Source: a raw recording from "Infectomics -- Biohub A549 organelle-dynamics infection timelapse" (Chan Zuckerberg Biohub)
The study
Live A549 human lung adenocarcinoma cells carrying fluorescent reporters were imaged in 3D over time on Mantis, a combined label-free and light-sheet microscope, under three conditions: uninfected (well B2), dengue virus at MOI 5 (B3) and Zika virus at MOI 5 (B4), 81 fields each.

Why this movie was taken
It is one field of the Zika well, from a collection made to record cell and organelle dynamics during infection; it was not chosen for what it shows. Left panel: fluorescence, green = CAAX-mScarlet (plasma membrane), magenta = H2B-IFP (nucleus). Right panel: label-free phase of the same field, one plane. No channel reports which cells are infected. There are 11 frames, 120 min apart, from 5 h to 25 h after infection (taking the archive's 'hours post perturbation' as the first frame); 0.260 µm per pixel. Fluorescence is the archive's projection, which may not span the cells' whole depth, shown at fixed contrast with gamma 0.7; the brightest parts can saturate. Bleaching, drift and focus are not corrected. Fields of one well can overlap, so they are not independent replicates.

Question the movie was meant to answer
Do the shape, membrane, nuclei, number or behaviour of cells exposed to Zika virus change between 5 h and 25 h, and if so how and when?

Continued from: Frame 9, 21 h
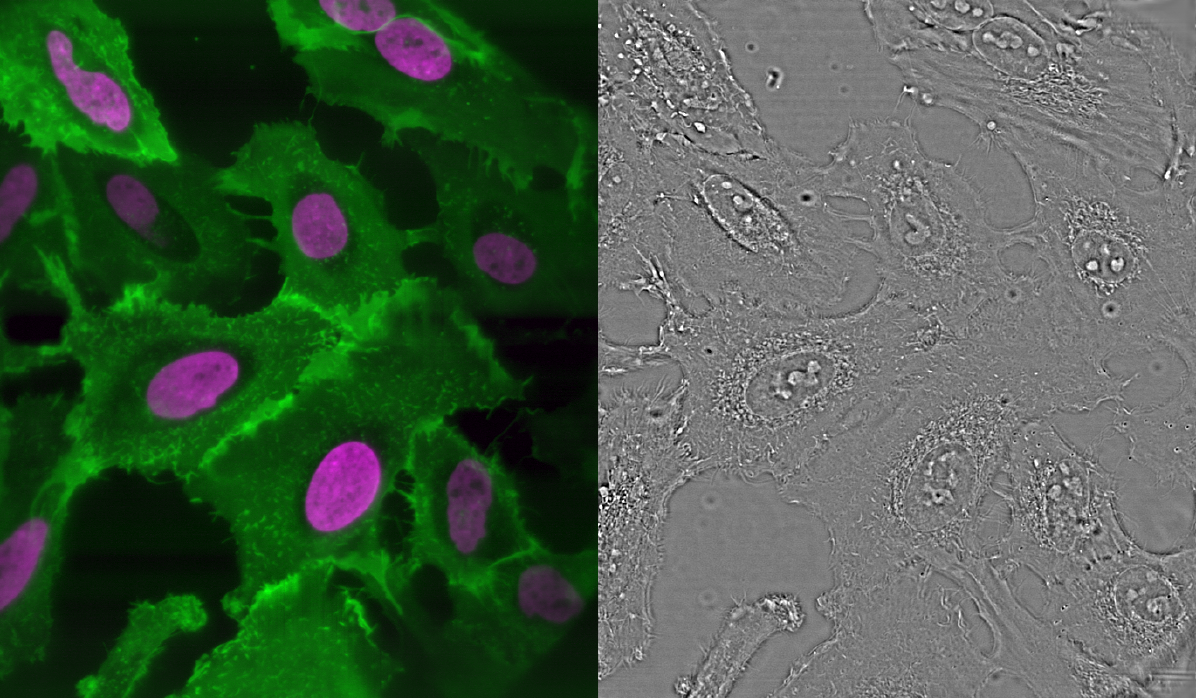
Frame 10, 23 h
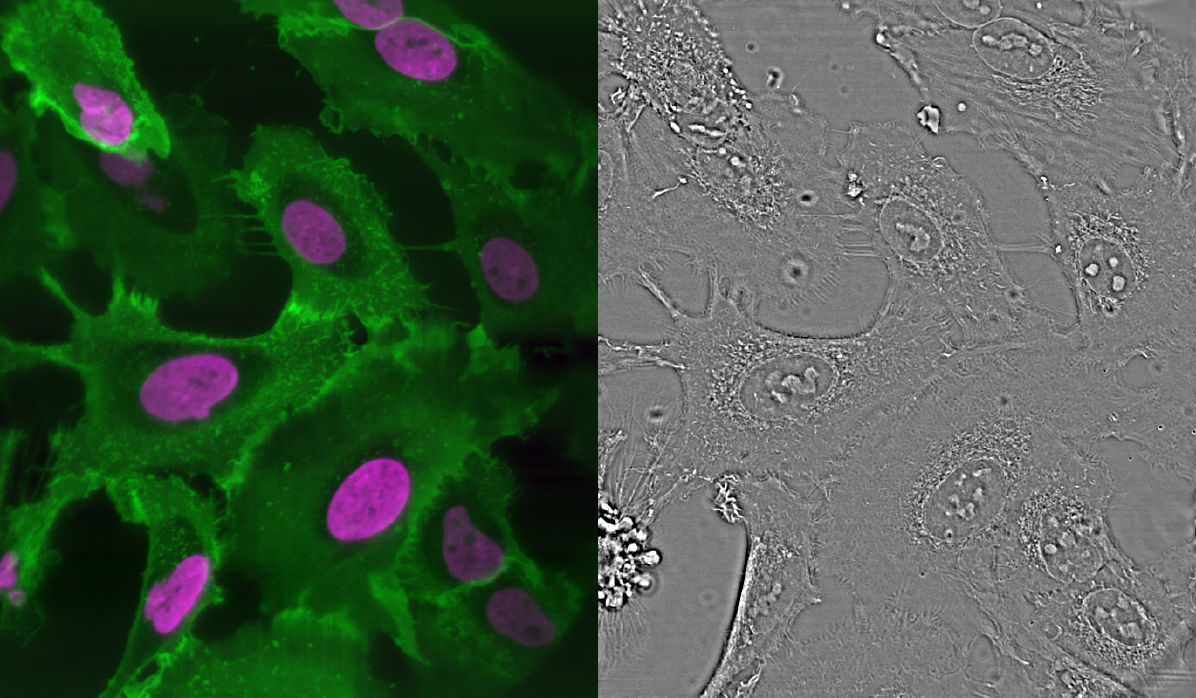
A cell at the lower left edge now probably is dying, the first convincing candidate in this field. It was spread at 21 h with a smooth nucleus, but has collapsed into a cluster of refractile blebs with radiating retraction fibres, and its visible H2B is in small, separate bodies. Apoptosis would explain both: caspases drive actomyosin blebbing and break up the nucleus. The field edge cuts the cell off, so abnormal division is not excluded, nor is Zika identified as the cause.

Beside it, a cell with a lobed nucleus has moved in, probably the owner of the crumpled protrusion seen there earlier. The central cell has flattened further, losing most surface ridges and closing the gap beside the upper daughter. The daughters' nuclei are about 9 µm closer, so their separation was temporary. The upper cell has pulled away from neighbours, leaving thin tethers. The upper left cell is narrower and more blebbed, and its nucleus has contracted from about 250 to 180 µm² with brighter H2B and visible folds, consistent with compacting chromatin in a cell retracting under stress.

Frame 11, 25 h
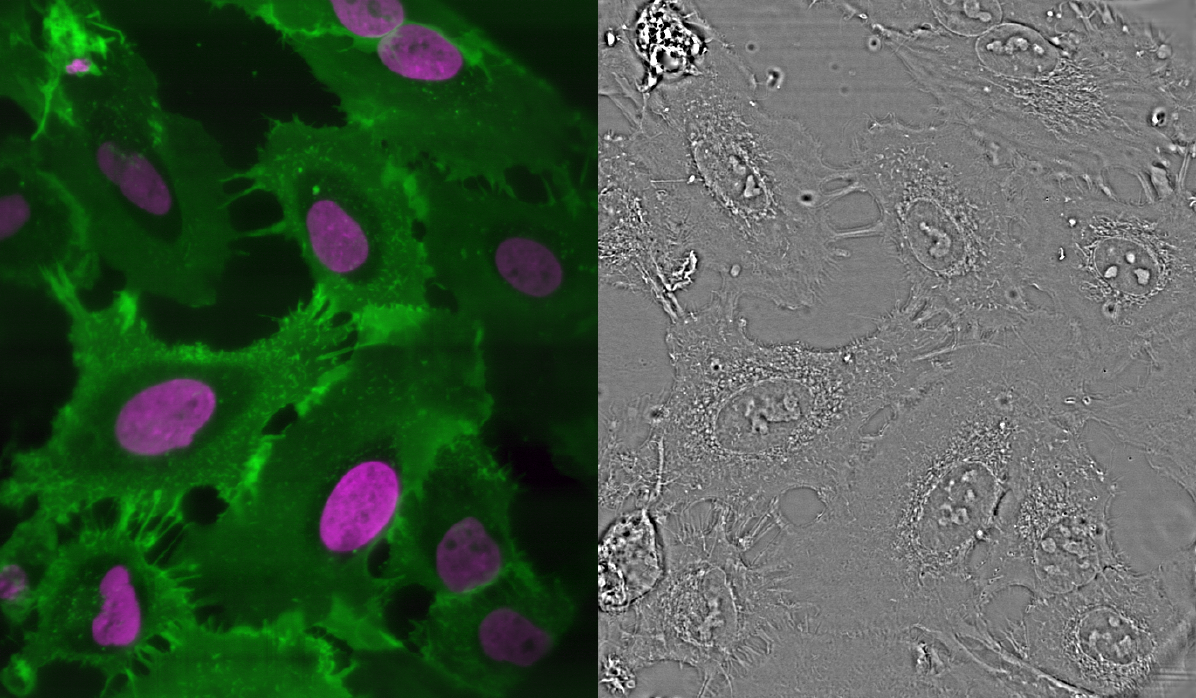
The upper left cell now probably has died or is dying, the second candidate after 21 h. It has detached its long body and collapsed into a refractile, vacuolated cluster of crumpled membrane with trailing fibres, and its H2B has shrunk from about 180 µm² to a small clumped mass of roughly 20 µm². Over nine-tenths of its H2B signal is gone, so the rest is lost or lies outside the projection. Apoptotic contraction and chromatin condensation fit its progressive blebbing and nuclear compaction. The nucleus beneath it is now fully exposed and intact, supporting my view that its partial filling was optical. The lower left candidate is smoother and rounder, with visible internal cavities and a single, fainter H2B body; blebs may have merged as it swells, but recovery is not excluded.

Survivors keep rearranging: the lobed-nucleus cell has respread, its nucleus moving about 16 µm toward the dying lower left cell, the left-hand neighbour's nucleus has shifted about 10 µm from the central cell while holes open in their seam, and the upper daughter's nucleus has rounded.

Late deaths could reflect Zika, but without an infection marker neither can be attributed to it.

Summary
A549 cells hold a spread shape by balancing actin-driven protrusion against actomyosin contraction and adhesion turnover, while the plasma membrane folds or unfolds to fit. Between 5 and 7 h the upper left cell probably divided: one grainy nucleus became two in flat cells with a membrane between them. From 5 to 13 h, individual cells ruffled, retracted and respread, with the central cell exchanging narrow arms for broad lamellae by 11 h. Between 13 and 15 h, the lower right cell apparently divided; its daughters had respread by 17 h with nucleoli and fuller nuclei. Mitosis itself was caught in neither. From 15 to 21 h, a blebbed upper cell flattened and joined its neighbours. The central cell and left-hand neighbour lost surface folds and extended a toothed seam, probably drawing on stored membrane to spread. Contacts then partly reopened, with holes and tethers at 25 h. Two candidate deaths came late: a lower left cell collapsed by 23 h, and the bright cell at the upper left compacted its nucleus by 23 h and detached by 25 h. Most nuclei stayed intact.

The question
Partly: the movie shows when cells changed, but not whether Zika caused it. Shape and membrane changed in every interval, mostly reversibly. Cells covered about 45% of the field until 15 h and 55% from 17 h, partly by entry from the edge; three uninfected fields also filled in. Two divisions are inferred, by 7 h and 15 h, and two deaths are probable at 23 and 25 h. The uninfected fields also show divisions, ruffles, blebbed margins, lobed nuclei and micronuclei, so none of these marks infection. I saw no comparable collapse with shrunken chromatin in those fields, but two in another field of the Zika well, at 17 and 25 h. That leans toward a viral contribution to late death, but the fields are few and the lower left cell here is cut by the edge. In A549 cells at lower dose, 24 h brought no visible death (PMC8265652), so stress or chance remain possible. Cell number cannot be judged because cells cross the edges, and I saw no widespread rounding or vacuolation.

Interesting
First, blebbing did not predict death. The upper cell blebbed at 15 h and recovered, whereas the cell that died at the upper left combined refractile bodies at 21 h with a nucleus that shrank and brightened by 23 h. Its nucleus had been bent since 17 h, so compaction, not bending, may mark commitment; this is a tentative idea from two cells. Faster imaging with caspase and membrane-permeability reporters, followed by viral-antigen staining, would test it.

Second, the left-hand neighbour's nucleus doubled in projected area, from about 200 to 430 µm², and lost its lobes, while its total H2B signal rose by about 70% from 7 to 25 h as the central nucleus stayed nearly level. Growth through S phase with flattening would explain this; better capture by the projection could too. A replication reporter and full nuclear volumes would separate these.

Third, a cell lobed since 5 h apparently divided, and its upper daughter's lobed nucleus rounded by 25 h. Lobing may be mechanical and reversible rather than a fixed defect; I am moderately sure. Lamin imaging, actomyosin inhibition and chromosome counting would test it.

